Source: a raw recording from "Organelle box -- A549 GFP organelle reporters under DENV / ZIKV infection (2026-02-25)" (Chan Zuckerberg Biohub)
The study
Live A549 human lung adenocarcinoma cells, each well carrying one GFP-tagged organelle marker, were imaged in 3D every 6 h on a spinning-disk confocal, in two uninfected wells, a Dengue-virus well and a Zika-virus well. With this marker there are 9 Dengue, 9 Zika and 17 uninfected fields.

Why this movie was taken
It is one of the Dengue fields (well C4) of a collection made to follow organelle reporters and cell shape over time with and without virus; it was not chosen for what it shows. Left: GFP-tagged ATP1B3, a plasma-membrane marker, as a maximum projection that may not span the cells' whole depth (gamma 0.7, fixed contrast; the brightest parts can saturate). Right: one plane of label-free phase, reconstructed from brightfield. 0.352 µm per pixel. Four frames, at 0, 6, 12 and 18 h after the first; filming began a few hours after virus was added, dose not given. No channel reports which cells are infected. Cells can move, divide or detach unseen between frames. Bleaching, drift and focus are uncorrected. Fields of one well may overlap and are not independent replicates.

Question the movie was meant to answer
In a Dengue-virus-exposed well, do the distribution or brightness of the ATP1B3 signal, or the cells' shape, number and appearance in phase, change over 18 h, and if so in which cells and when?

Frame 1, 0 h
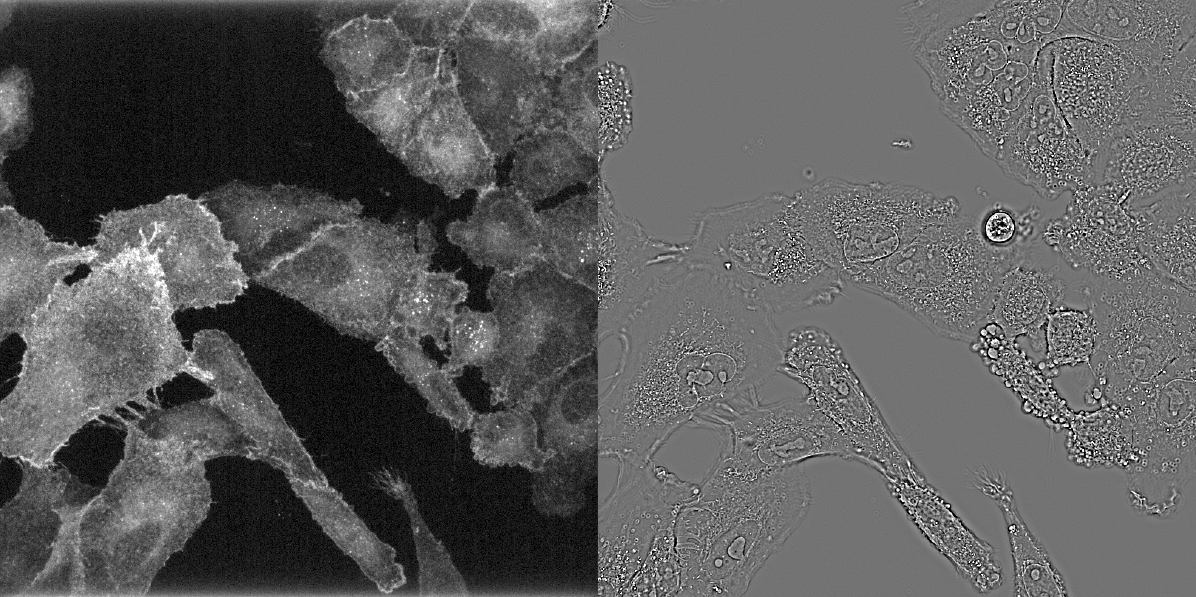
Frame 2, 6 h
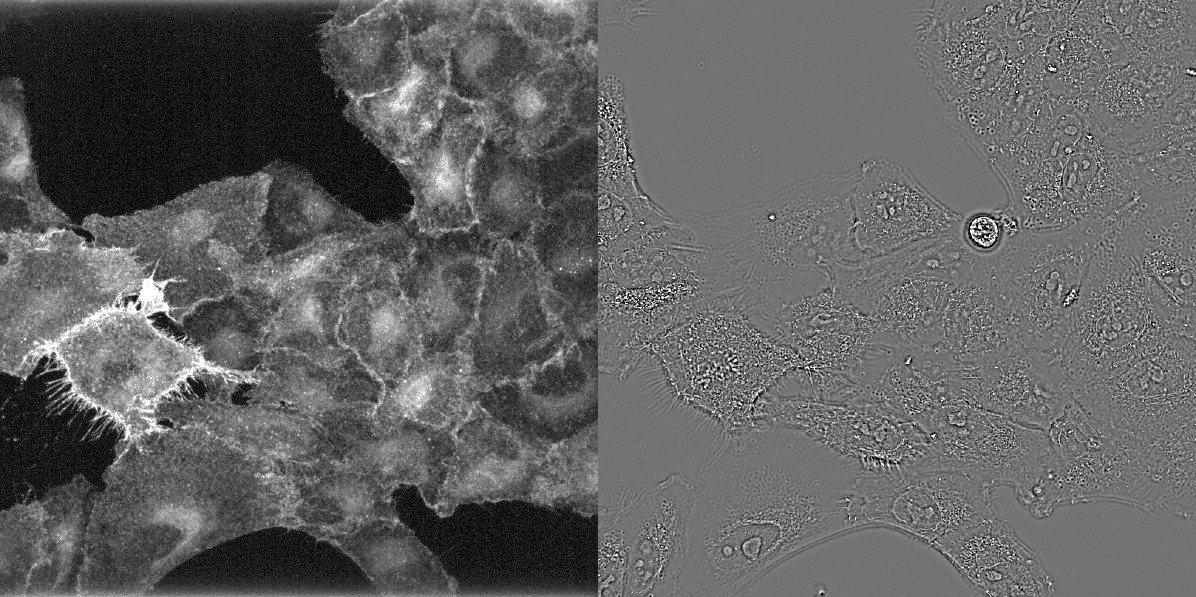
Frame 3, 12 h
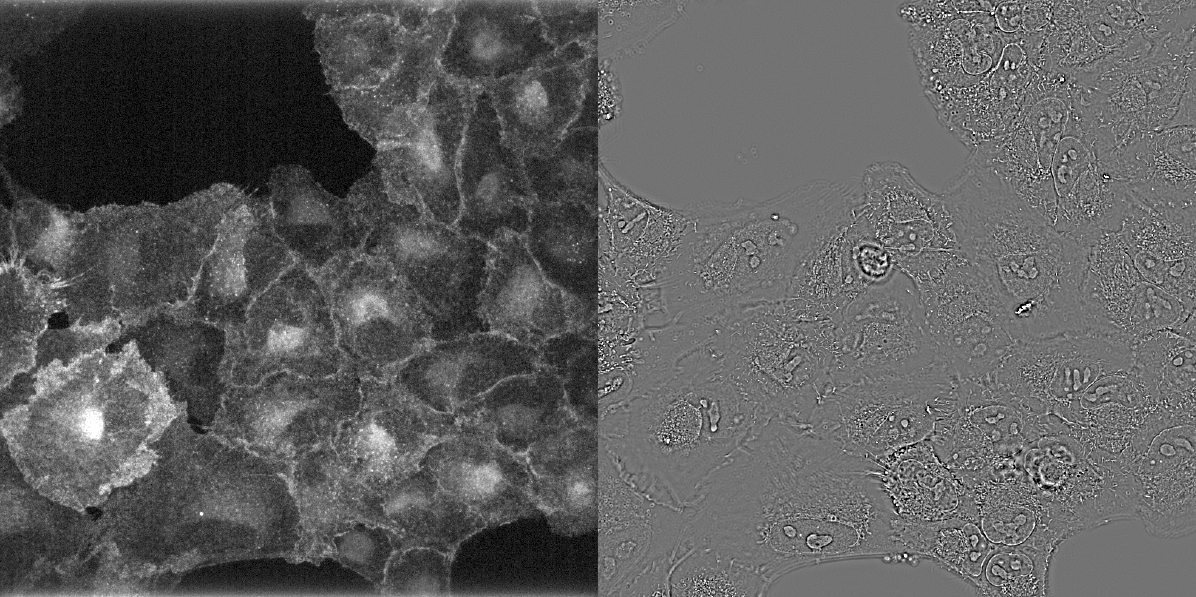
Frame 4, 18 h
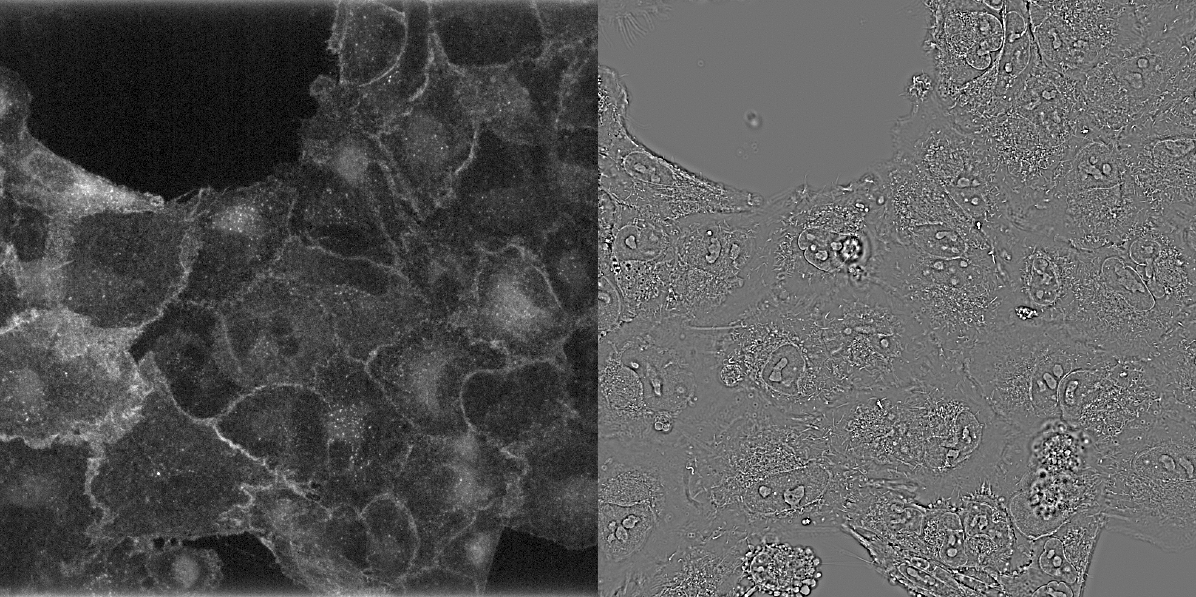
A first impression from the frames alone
Field-wide loss of tagged ATP1B3 while the sheet stays mostly intact. Frames: ATP1B3 signal over cells falls by about 23% from 6 to 12 h and 46% by 18 h (earlier notes), although most cells stay flat with clear nuclei. Two other fields of this Dengue well also dim, and three uninfected fields stay within 10%. Summed signal falls too, so spreading alone is not enough. Knowledge: Dengue-2 represses host translation, and ATP1B3 in nuclear extracts of infected A549 cells had halved by 28 h (PMC3966871, PMC5225315). Inference: cells may make less pump subunit or remove it faster before overt damage. Such an even drop could mean widespread infection, a secreted host signal reaching bystanders, or a well-specific focus or depth shift.

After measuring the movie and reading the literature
Tagged sodium-pump subunit fades in virus-exposed wells
In four of four imaged fields of lung cells exposed to dengue or Zika virus, the glow of a tagged sodium-pump subunit fell by about a third to a half between 6 and 18 hours, while in two of two uninfected fields it held roughly steady; with one well per virus, the cause is untested.

What is untested comes first: no channel marks infection, protein synthesis or degradation, cells were not tracked, the projection may miss part of the cells' depth, and there is one well per virus. Cause and mechanism are therefore inference.

The dimming itself is in the pixels. Mean ATP1B3 signal over cells in the Dengue field went 214, 243, 187, 121 at 0, 6, 12 and 18 h: up 14%, then down 23% and 50% from 6 h. Summed signal fell to 0.56 of the 6 h value although cells covered more of the field. All 27 of 27 tiles were dimmer at 18 h, and bright and faint parts shrank alike.

It repeats in 3 of 3 other virus fields (18 h / 6 h ratios 0.59, 0.54, 0.68) and in 0 of 2 uninfected fields (1.05, 0.97; 0.92 and 0.86 with another mask), where total signal rose by 35-41%. The first reader treated this as a Dengue finding; Zika does the same, and there the fall is under way by 6 h.

Could imaging have produced it? Not by display scaling or detector gain: noise at matched brightness is constant. Background and phase texture are stable. Reduced excitation or a depth shift confined to the virus wells is not excluded. In one Zika field a large cell kept 93% of its 6 h level while the rest fell to 63%, which argues against it there, though that cell had dropped from 0 h. The Dengue field has no such control: its brightest region fell to 0.53 and the rest to 0.50.

The simplest reading is less synthesis with continuing turnover; a stop at 6 h would imply a half-life of about 14-19 h (inference, ignoring cells entering or leaving). Dengue and Zika are reported to repress host translation, but another A549 study saw arrest with dengue-4 and not Zika, and most proteins in dengue-2-infected A549 barely change. Selective removal and a secreted signal remain open. 'Before overt damage' is fair for most cells by eye, not all: some round, granular cells appear by 12-18 h.

No paper accompanies the data. The nearest known result is that ATP1B3 was halved in nuclear extracts of dengue-2-infected A549 cells at 28 h. New here are the live time course, the near-uniform loss and the fall with Zika. It is a new case of a known kind. The next checks are the other organelle markers in the same conditions, full-depth sums, and infection plus endogenous ATP1B3 staining in replicate wells.

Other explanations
1. Selective removal of the pump (endocytosis, ubiquitination, ER quality control): about 0.2. For: ATP1B3 is among the 44 nuclear-fraction proteins cut at least two-fold in DENV-2 A549. Against: no visible surface-to-interior shift in DENV_4. Removal with prompt degradation would look the same as reduced synthesis.
2. Secreted signal acting on bystanders: about 0.1. For: nearly every tile dims; TRAIL lowers Na,K-ATPase in non-infected neighbours in influenza (PMC5394420). Against: no infection marker, so widespread infection fits equally; one Zika cell holds its level from 6 h.
3. Well-specific depth, illumination or bleaching: about 0.15-0.2. For: one well per virus; a near-proportional loss with no spared Dengue cell is what less excitation would give; the projection may not span the cells' depth. Against: both virus wells and neither control well; stable background, phase, fine detail, gain and noise; no strong tilt across DENV_4; the spared Zika cell speaks for the Zika well only.
4. Crowding or spreading: below 0.05. At similar cell cover (0.69-0.78) control means are 228-248 against 121 in DENV_4 frame 4, and the sum falls.
5. Tag or reporter only: about 0.05, untestable here.

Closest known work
Nearest, PMC3966871 (opened): DENV-2 in A549, SILAC at 28 h, multiplicity 5, ATP1B3 ratio 0.50 from 4 peptides in the nuclear extract, done once; that fraction held some membrane proteins. Same protein, cell line, virus and direction. Left as new: a time course in living cells, its near-uniformity over the field, and the matching fall with Zika.
PMC5225315 (opened): DENV and ZIKV repress host translation, DENV also in A549; ATP1B3 not mentioned in the passages read.
PMC10653888 (opened): A549, translation arrest with DENV4 but not ZIKV; conflicts with a simple shared shut-off.
PMC5394420 (opened): review; influenza-linked TRAIL lowers Na,K-ATPase in non-infected neighbours.
PMC7363852 (opened): pump inhibitors block ZIKV; nothing on ATP1B3 amount in the passages returned.
PMC8283768, PMC7073107 (abstracts only): beta-subunit ubiquitination and ER retention in high CO2.
PMC11242325 (opened): no half-life value found.

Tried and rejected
Rejected: detector gain or contrast change (noise at matched brightness constant); saturation (falls); mask-threshold dependence (three thresholds agree); spreading or density; selective perinuclear or surface loss in DENV_4 (a coarse patch measure that also catches bright cells).
Weak: defocus (fine detail not reduced, a check, but it varies in controls too). Bleaching is judged only against the controls.
Went against the reading: no spared cell in DENV_4; spared Zika cell falls to 0.77 from 0 h; fine detail in ZIKV_6 drops at 18 h (25.8 against 44.1 at 6 h), which may reflect that one bright cell dominating or some blur; controls dip 8-14% with one mask; DENV signal rises from 0 to 6 h.
First texture script failed and was rerun. Cell tracking and nuclear counts were not attempted.

